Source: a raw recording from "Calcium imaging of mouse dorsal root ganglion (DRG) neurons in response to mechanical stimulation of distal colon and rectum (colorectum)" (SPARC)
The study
The authors image whole ganglia (T12 to S1) kept ex vivo and still connected to the colorectum, to find which sensory neurons respond to mechanical and chemical stimulation of the gut and where they lie.

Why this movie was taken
It is one of many recordings, not selected for its content. It shows the L1 DRG of a female mouse, 18.5 weeks, zymosan group. VGLUT2 sensory neurons express GCaMP6f (brighter when calcium rises). The stimulus, read from the file name, is probably graded distension, 15 to 60 mmHg; onset times are not recorded. Only a small share of a ganglion's neurons serve the colon. Top: widefield fluorescence, reduced in size. Bottom: same field, aligned, each spot's rise over its baseline relative to its surroundings (black none, white 4%), lightly smoothed in space and time; it hides field-wide changes, and focus shifts, movement or drifting debris can light it up. Rings or crescents there when tissue shifts are probably dust on the optics. 175 frames, about 35 s (timed from this mouse's other recordings); one frame in 12 kept, so brief events can be missed. Scale not recorded.

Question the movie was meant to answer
Do any neurons in this ganglion change their calcium signal during the recording, and if so where and when?

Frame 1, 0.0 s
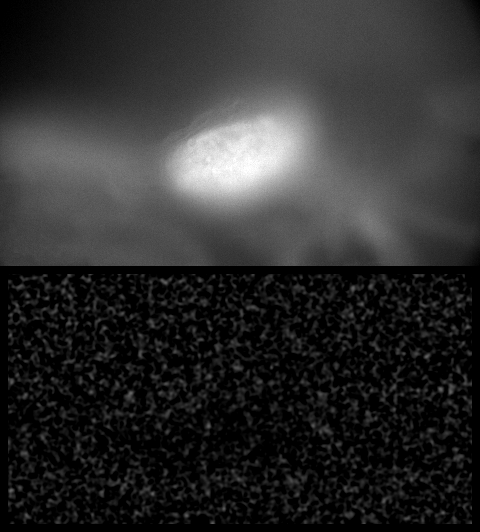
The L1 ganglion houses the cell bodies of sensory neurons, each with one axon that splits into a branch to the periphery and a branch to the spinal cord. Here the ganglion is the bright oval, with dimmer, out-of-focus tracts at both ends that are probably its root and spinal nerve. Its fluorescence comes mostly from tightly packed VGLUT2 neurons holding GCaMP6f at resting calcium, plus tissue autofluorescence; rounded, soma-like outlines show along one edge.

Colonic afferents reach L1 mainly through the lumbar splanchnic nerve. Stretch of the gut wall opens mechanically gated channels in their endings, and the spikes travel to the ganglion, where those that invade the soma open voltage-gated calcium channels and brighten GCaMP6f. Graded distension probably tests which somata are recruited and at what pressure. Zymosan is used in other work to provoke colonic inflammation and sensitise such afferents, but one recording cannot show that effect.

One tiny spot inside the ganglion, toward the end nearer the broad tract, is the strongest local rise there, roughly 1% above its baseline, but in a single frame it barely exceeds the speckle and cannot yet be called an active neuron. Elsewhere the ganglion carries only fine speckle, somewhat weaker than over the tissue around it, as expected of camera noise where the signal is strong. Steadily raised calcium would be hidden in the baseline, so this means little detectable local rise, not proven silence.

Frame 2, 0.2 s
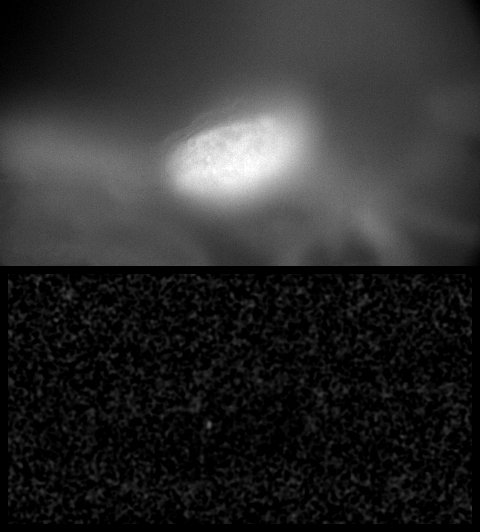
One small spot inside the ganglion is now a candidate active neuron, with GCaMP6f fluorescence about 1 to 2% above its later level. It is compact, about as wide as a single soma, lies toward the end of the ganglion nearer the broad, dim tract, and falls among rounded, soma-like outlines, so a single cell body is a plausible source. It holds the place of the faint spot at 0.0 s, and stands out now mainly because the surrounding speckle has weakened, not because the spot clearly brightened.

If this is calcium, the neuron was probably already slightly raised when recording began, through ongoing firing or the tail of an earlier burst, so it cannot be tied to distension. A slight shift of a bright cell edge could look the same, and smoothing in time means these two frames are not independent. The rest of the ganglion shows no other clear local rise.

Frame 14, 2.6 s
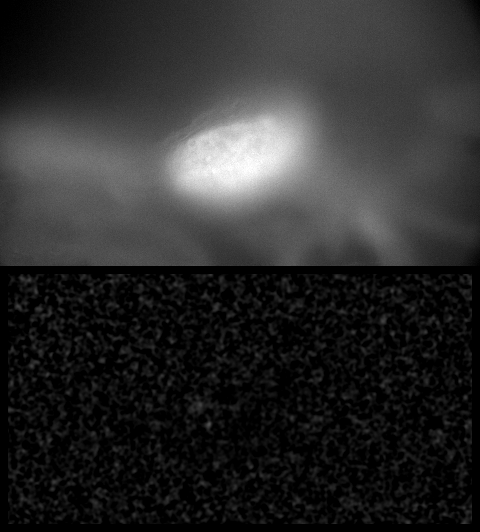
A second candidate joins the first: near the ganglion's edge, beside the compact spot, a broader, softer patch of GCaMP6f signal builds through the first half second and reaches about 0.8 to 1% near 1.8 to 2.0 s. It is slightly dimmer at 2.6 s, by no more than its frame-to-frame noise. The patch is several somata wide, which fits a neuron below the focal plane, its light scattered by cells above, or a few neighbouring somata rising together.

The first candidate holds its place and fades a little after about 1 s. In DRG somata GCaMP6f usually returns to baseline within 1 to 2 s of a spike (PMC6513768), so such a slow fall would suggest continued, slowing firing or slow calcium clearance from a large soma, unless the change is not calcium.

The two differ in timing, which argues mildly against one shared tissue shift, though a small focus change could still affect them differently. Both rises are only about 1%. With no known stimulus onset, spontaneous firing is as plausible as distension. The rest of the ganglion shows no comparable lasting rise.

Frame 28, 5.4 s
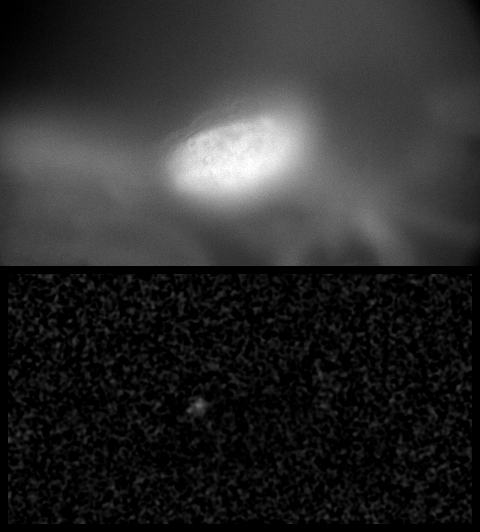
The neuron, or small cluster, behind the broad patch at the ganglion's edge steps up again at 3.0 s and holds raised calcium. Its GCaMP6f signal climbs from about 0.8 to 1.1%, peaks near 1.4% at 5.0 to 5.2 s, and keeps a brighter core. No other part of the ganglion changes comparably once the small tissue drift is compensated, so a ganglion-wide focus or position change does not explain it.

In another recording of this ganglion, at the same focus but with fluid flow along the gut lining, one sharply outlined soma at the core of this patch fires strongly. A neuron that can respond to the gut therefore lies here. The present patch is about three times as wide as that soma and far dimmer, so the light probably comes from a deeper neighbour, or from several cells, perhaps including it. A rise of over two seconds suggests repeated firing, since a single spike's signal would probably fade sooner. A small spot beside it, toward the ganglion's near end, hints at another cell but is not steady enough to count.

The compact candidate dims at 3.0 s, briefly recovers near 3.5 s, and is faint by 5.4 s, out of step with its neighbour. Nothing ties the activity to distension yet.

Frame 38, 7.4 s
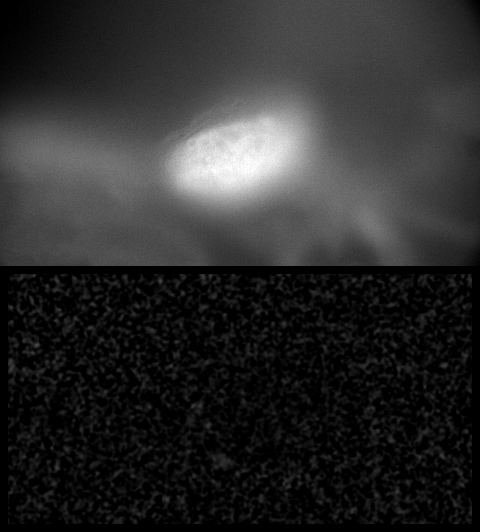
The neuron or small cluster at the ganglion's edge is now losing its calcium signal. GCaMP6f there starts to fall at about 5.6 s, is near half its peak from 6.2 to 7.0 s and is barely above the speckle by 7.4 s. Firing has probably slowed or stopped, letting pumps in the plasma membrane and endoplasmic reticulum, together with mitochondria, clear the calcium. A distension ending, an adapting ending and a spontaneous bout finishing would all look alike here. The ganglion also creeps sideways during this fall, by less than a tenth of a soma's width, but the fall remains when that creep is compensated, and the sharpness of other somata does not change, so a focus shift is less likely.

Near the opposite edge of the ganglion, a third candidate begins: a broad, very faint patch shows at 6.0 to 6.4 s, then more clearly near 7.2 to 7.4 s, at about 0.7 to 0.8%. Like the edge patch it is several somata wide, so it could be a deep, blurred neuron, but needs to persist or recur to count. The first compact candidate remains a weak spot, easier to see now that its neighbour has faded.

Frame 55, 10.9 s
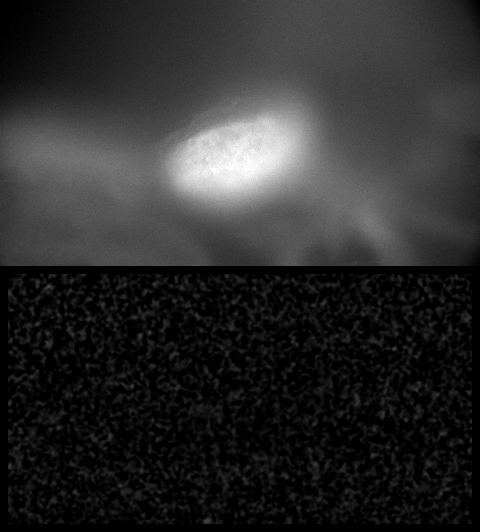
The ganglion returns to near quiet, with no neuron starting a clear calcium rise between 8.0 and 10.3 s. The third candidate, near the opposite edge, fades by about 8 s and does not return in this interval; its two short pulses could be a brief response in a deep soma, but remain close to the noise.

The first compact candidate is still there. Its spot shows at 7.6 to 8.0 and again at 9.3 s in exactly its earlier place, at roughly 0.6 to 0.8%, and dims after 10 s. It has thus been sinking since the recording began. One soma clearing calcium, or firing ever more sparsely, could do this, yet GCaMP6f in these somata usually recovers in 1 to 2 s, so so long a fall also suggests local bleaching or slow drift.

At 10.9 s a soft, very faint patch appears near the earlier active group. The same neuron or cluster may be starting to fire again, with calcium entering faster than it is cleared, but a rise well under 1% needs to persist. The quiet gap would fit either separate spontaneous bouts or a pause between distension steps.

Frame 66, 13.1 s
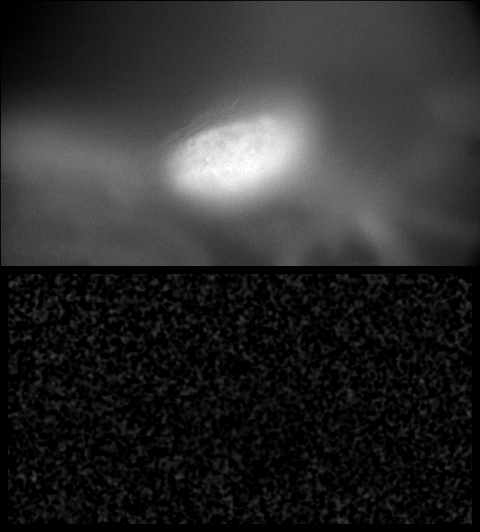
The ganglion stays quiet, and no neuron starts a detectable calcium rise. The faint patch near the earlier active group at 10.9 s is lost in the speckle by 11.3 s and does not build again, so it gives no support for renewed firing there. The first compact candidate has sunk to about 0.3% above its later level, seen only when many frames are taken together, and shows no new rise.

With little or no spiking, the somata's voltage-gated calcium channels would stay mostly closed and GCaMP6f would sit near its resting brightness. Sparse spikes, or spikes that fail to invade the soma, could still go unseen at this noise level, so the terminals in the gut need not be silent. Apart from brief, weak candidates, the quiet has lasted about five seconds since the edge group faded. That fits a finished bout of firing, but without onset times it cannot be matched to a gap between distension steps.

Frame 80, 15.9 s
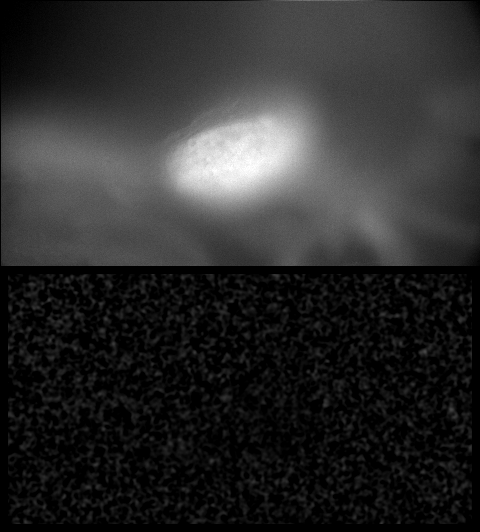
The ganglion remains quiet, and no neuron raises its calcium by an amount that can be told from noise. A very faint, soft patch near one edge at 14.9 s is gone by 15.5 s. It lies where the third candidate pulsed at 6.0 to 7.6 s, so the same deep soma may have fired again, but patches this strong also arise by chance elsewhere in the ganglion, and it does not settle the matter. The edge group does not return, and the first compact candidate continues its slow fade without a new rise.

Detectable activity has been absent or doubtful for roughly eight seconds, about as long as the edge group's bout. If the gut were held distended during this time, slowly adapting colonic afferents, known from other work to keep firing through a sustained stretch, would be expected to hold GCaMP6f raised in their somata. None is visible, so either the pressure is low now, or few such neurons lie near this focal plane, or their spikes are too sparse to build calcium in the soma. The recording cannot separate these.

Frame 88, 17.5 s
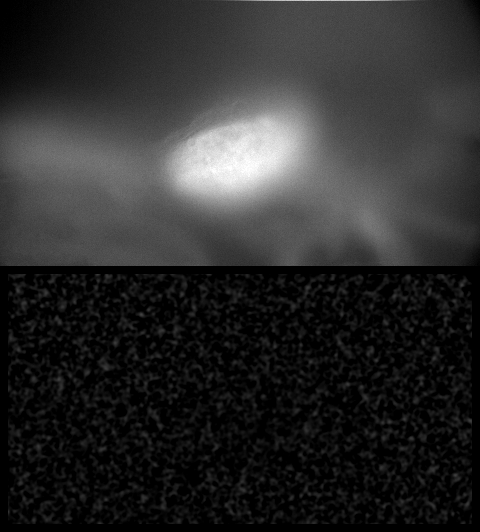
The ganglion stays quiet, and no neuron raises its calcium detectably. The change map over the ganglion holds only speckle that rearranges from frame to frame, no stronger than that over the surrounding tissue, and the edge group does not return.

Silence is the usual state of an uninjured sensory soma in other work: resting potassium conductances hold its membrane well below spike threshold, so its calcium channels open mainly when a spike arrives along the axon. The quiet therefore fits a lack of incoming spikes rather than failing cells, though this movie cannot test that.

The edge group's clear bout falls in the first 8 s of about 17.5 s. That could reflect one early stimulus or a spontaneous bout. The first compact candidate is different: it has sunk almost without a break since the start, with no onset and no recovery, so slow calcium clearance, local bleaching or slow drift explain it as well as firing does. The edge group's rise, step up and fall fit a simple steady drift less well.

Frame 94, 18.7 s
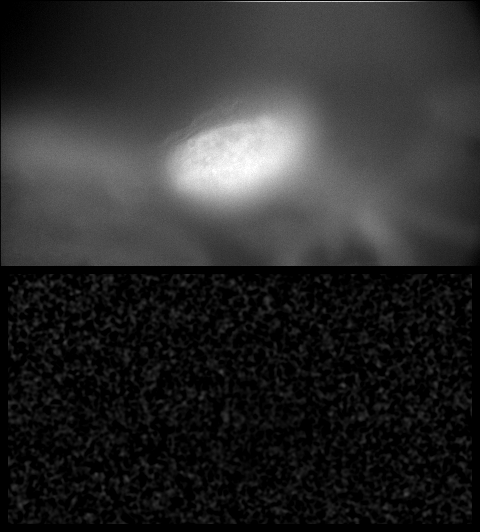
The ganglion stays quiet, and no neuron raises its calcium detectably between 17.5 and 18.7 s. The edge group does not return. A faint, thin streak near the middle of the ganglion at 18.7 s is no stronger than the speckle outside the tissue, and it brightens in the very frame in which the alignment of the field jumps by one step, so it does not count as a soma firing.

The thin blank margin at the borders marks that step; it also came and went on one side between about 12 and 16 s. The ganglion itself hardly moves when it appears: its creep over the whole recording so far is about a tenth of a soma's width. Because the ganglion is still connected to the colorectum, a change in gut pressure could tug on it through the nerve, but bath flow or vibration would do the same, so such tiny movement cannot serve as a stimulus marker. Any faint glow that appears together with a blank margin should be treated as displacement unless it persists and fills a rounded soma.

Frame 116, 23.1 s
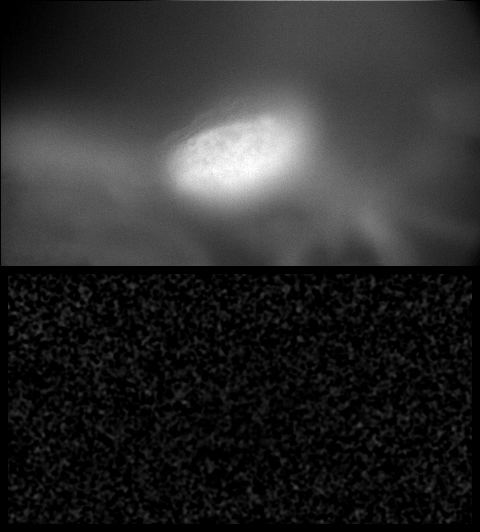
The ganglion stays quiet, and no neuron raises its calcium by an amount that stands out from noise between 18.7 and 23.1 s. The thin streak of 18.7 s does not persist. A few faint grains at the ganglion's end nearer the broad tract at 23.1 s are no stronger than the speckle over the surrounding tissue, so they do not count as a soma firing. The first compact candidate has sunk to where the speckle hides it, with no new rise on the way.

The blank margin along one border flickers on and off through this interval while the ganglion creeps only a fraction of its former drift, so it reports steps in alignment and not tugs from the gut. It says nothing either way about the edge group's earlier signal.

No new response has now appeared for about 15 seconds, apart from the doubtful patch at 14.9 s. If a pressure step fell within that time, no soma in view responded detectably, but the unknown stimulus timing prevents calling these neurons insensitive to distension.

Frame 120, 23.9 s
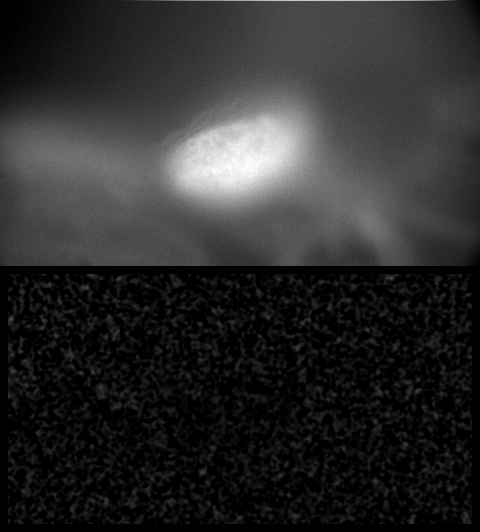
The ganglion stays quiet, and no neuron raises its calcium detectably between 23.1 and 23.9 s. The edge group does not return, and the few faint grains seen near the ganglion's end at 23.1 s do not persist.

A loose, very faint clump appears at 23.9 s over the broad, dim tract rather than over the ganglion. That tract probably carries axons, and a spike passing along an out-of-focus axon bundle would be expected to give a weaker, more elongated signal than one invading a soma. Seen once and no stronger than the speckle elsewhere, the clump is best read as noise.

The thin blank side margin is gone from 23.5 s, but the ganglion has barely moved; the alignment has stepped back by one unit. The change is far too small to link to gut pressure.

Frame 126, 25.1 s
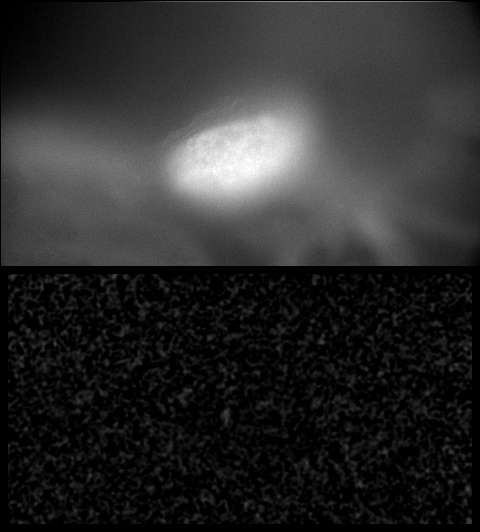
No neuron can be shown to fire here, although a small mark near the middle of the ganglion briefly looks like one. A compact, slightly elongated spot is absent at 24.7 s, shows at 24.9 s and is strongest at 25.1 s, roughly 1 to 1.5% above its surroundings. An onset within about 0.2 s would suit a spike or short burst reaching a soma, opening its calcium channels and filling GCaMP6f faster than the calcium can be cleared.

The timing argues against that. Before smoothing, the brightening is confined almost entirely to 25.1 s, the same moment at which the alignment steps and the thin blank margin returns; its appearance at 24.9 s is only smoothing in time. The streak of 18.7 s arose at this same place, also in the frame of such a step. A textured spot in the tissue that is sensitive to displacement explains both better than a sparsely firing cell. The first faint arc along the ganglion's long edge appears with the same step, and is not shaped like a filled soma. A calcium response would need to outlast the step and decay gradually.

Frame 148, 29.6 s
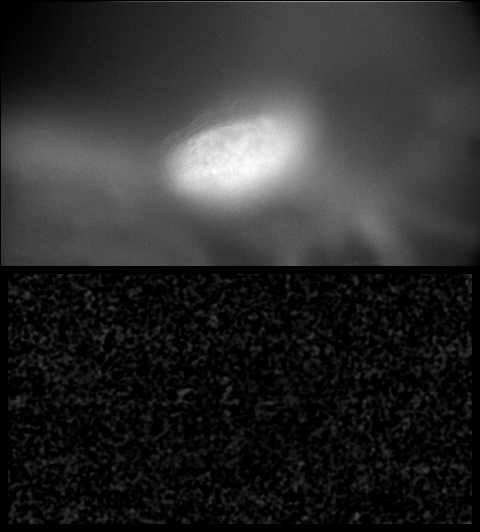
The ganglion shows no neuron with a sustained calcium rise between 25.1 and 29.6 s. The middle spot of 25.1 s is lost by 25.9 s. One spike or a short burst could clear that quickly, but with its onset tied to the step in alignment there is little left to support a firing neuron.

Two faint arcs instead persist along one long edge of the ganglion, one toward the broad tract and one nearer the middle. They strengthen slowly from 25.1 s to a maximum of about 0.6% near 28 to 29 s, throughout the period in which the blank margin is present. Around 28 s the second closes into a nearly complete ring, wider than any soma seen to respond in this ganglion. Calcium entering a cell body should fill a rounded area and not outline it. Thin curves that start with the step in alignment fit dust on the optics, displaced relative to the tissue. The edge group's earlier signal was a filled patch with no blank margin present, so the arcs do not undermine it. No clear distension response appears.

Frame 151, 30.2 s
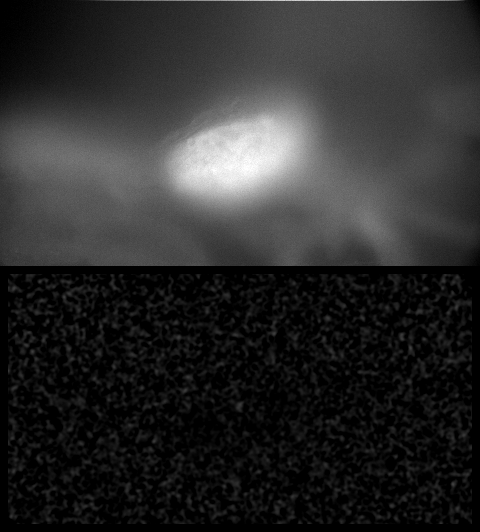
The ganglion is back to quiet, and the two arcs along its long edge now look like displaced dust and not neurons firing. Both weaken at 29.6 to 29.8 s and are lost in the speckle by 30.0 to 30.2 s, as the thin blank side margin also disappears and the alignment steps back. Two somata that had held raised calcium for several seconds would have to clear it through pumps and mitochondria, and would be expected to fade more gradually and not in such close step with each other and with the field. The firing explanation is therefore very weak, although smoothing in time blurs the exact order.

A tiny, faint spot appears near the middle of the ganglion at 30.2 s, some three soma widths from the mark of 25.1 s, so it is not the same cell. One cell firing sparsely could do this, but it follows directly on the step in alignment and barely exceeds the speckle, so it does not yet count. The edge group does not return, and no distension response is evident.

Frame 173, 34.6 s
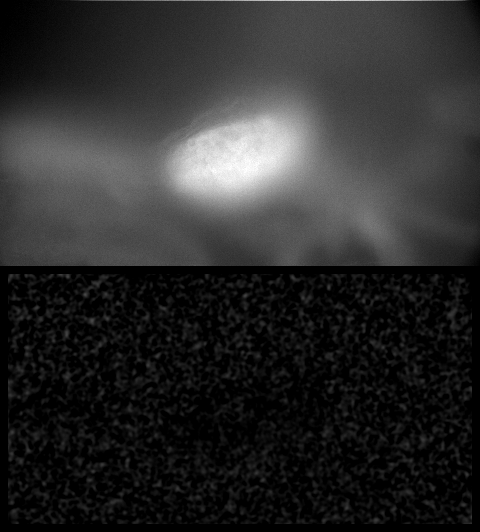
The ganglion ends the recording quiet, and no neuron holds a detectable calcium rise between 30.2 and 34.6 s. The tiny mid-ganglion spot of 30.2 s lasts to about 30.6 s, and its place brightens once more, by about 1% near 31.4 s, before staying at noise level. Two such blips are weak support for a sparsely firing cell, the first having followed a step in alignment. The speckle over the ganglion stays weaker than over the surrounding tissue, and a faint curved trace at 34.6 s lies outside the ganglion, so it is not a soma.

Across the roughly 35 s, the best candidate remains the neuron or small cluster at the ganglion's edge, raised by about 1 to 1.5% from the first second to about 8 s. Repeated firing explains it better than movement or a shared focus change, but it never recurs. The other candidates are weaker. If pressure rose in steps within this recording, a soma with a low threshold would be expected to respond more than once; none does, although a single response could come from an adapting or high-threshold cell. The quiet fits few colonic neurons in view, spikes too sparse to detect, or no stimulus reaching them, and does not show insensitivity to distension.

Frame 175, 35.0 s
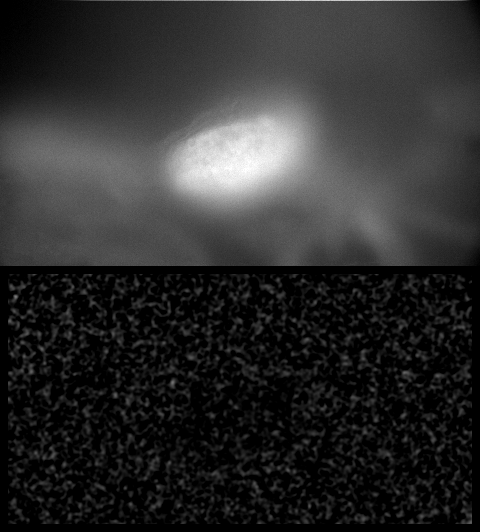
The ganglion stays quiet to the last frame, with no neuron raising its calcium detectably between 34.6 and 35.0 s. Neither the edge group nor the first compact candidate returns. One small grain at 35.0 s is slightly brighter than its neighbours, but it lies just outside the ganglion's bright body, was not there at 34.8 s, and has similar grains elsewhere, so it gives no evidence of a soma firing.

The speckle strengthens at 35.0 s across the whole field, including tissue without packed somata. A volley of spikes would brighten particular cell bodies instead. The likely cause is that smoothing in time has fewer frames to average at the end of the recording, as it did at 0.0 s.

The answer is therefore unchanged: the edge group's early rise, from the first second to about 8 s, is the most plausible sustained neuronal response, not tied to distension. The compact spot only sank from the start, which leaves its cause open.

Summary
The L1 ganglion holds the somata of sensory neurons whose endings reach peripheral targets, including, for a small share, the colon. Spikes that invade a soma open its voltage-gated calcium channels and brighten GCaMP6f; pumps and mitochondria then restore resting calcium. In this movie most neurons stay near an unchanging baseline. A broad patch near the ganglion's edge, perhaps one deep neuron or several neighbours, rises in the first half second, steps up at 3.0 s, peaks near 1.4% at 5.0–5.2 s, and is gone by about 8 s. It survives compensation for the ganglion's slight creep, and other cells stay equally sharp, so repeated firing explains it better than movement. A compact, soma-sized spot, present at 0.0 s, instead sinks slowly through the recording, by nearly 3% in all. A third, faint patch near the opposite edge pulses at 6.0–7.6 s, with a doubtful repeat at 14.9 s. The mid-ganglion marks at 18.7 and 25.1 s and the two arcs from 25.1 to 30.0 s come with steps in the alignment, so they are probably displacement and dust. The ganglion ends quiet.

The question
Probably yes, in one place. The edge group is raised from the first second to about 8 s, most clearly from 3.0 to 5.6 s. In another recording of this ganglion at the same focus, with flow along the gut lining, a sharp soma at this patch's core responds strongly, so a gut-responsive neuron lies there. The present patch is about three times wider and much dimmer, so it may be a deeper neighbour or a group, not that same cell. The compact spot has no onset, and may be slow calcium clearance, bleaching or drift. The third patch is weak. Otherwise, as at 17.5 and 35.0 s, no neuron rises above noise. Nothing can be tied to distension, because onset times are missing. Sparse spikes, deep cells and ganglion-wide changes could be missed, so silence is not proven.

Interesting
1. The edge patch may be several neighbouring somata active together. In mice with a different colonic inflammation, coupling between the satellite glia of DRG neurons increases (PMC4602093), so zymosan might promote joint activity. Confidence is low: one blurred neuron could look the same. Confocal or two-photon imaging, a gap-junction blocker, and untreated mice would test it.

2. The edge patch steps up at 3.0 s after a first, lower rise, which could mean two bouts or the recruitment of a second cell as pressure grows. Confidence is low to moderate; the slight dip before it is within noise. In earlier work with this method one spike usually gives more than 3% in a DRG soma (PMC6513768), so a rise near 1% suggests light diluted by out-of-focus tissue. The full-rate recording, a calcium-insensitive reference label, and nerve recording during logged pressure steps would test this.

3. The compact spot sinks for half a minute, although GCaMP6f in these somata usually recovers in 1 to 2 s, and the same place stays level in another recording at this focus. It could be a neuron recovering from strong earlier firing, or a bleaching or drifting bright structure. Confidence in calcium is low. A longer baseline before the stimulus and a reference label would separate these. Retrograde labelling from the colon, with potassium depolarisation as a positive control, would show whether it is a responsive colonic neuron.

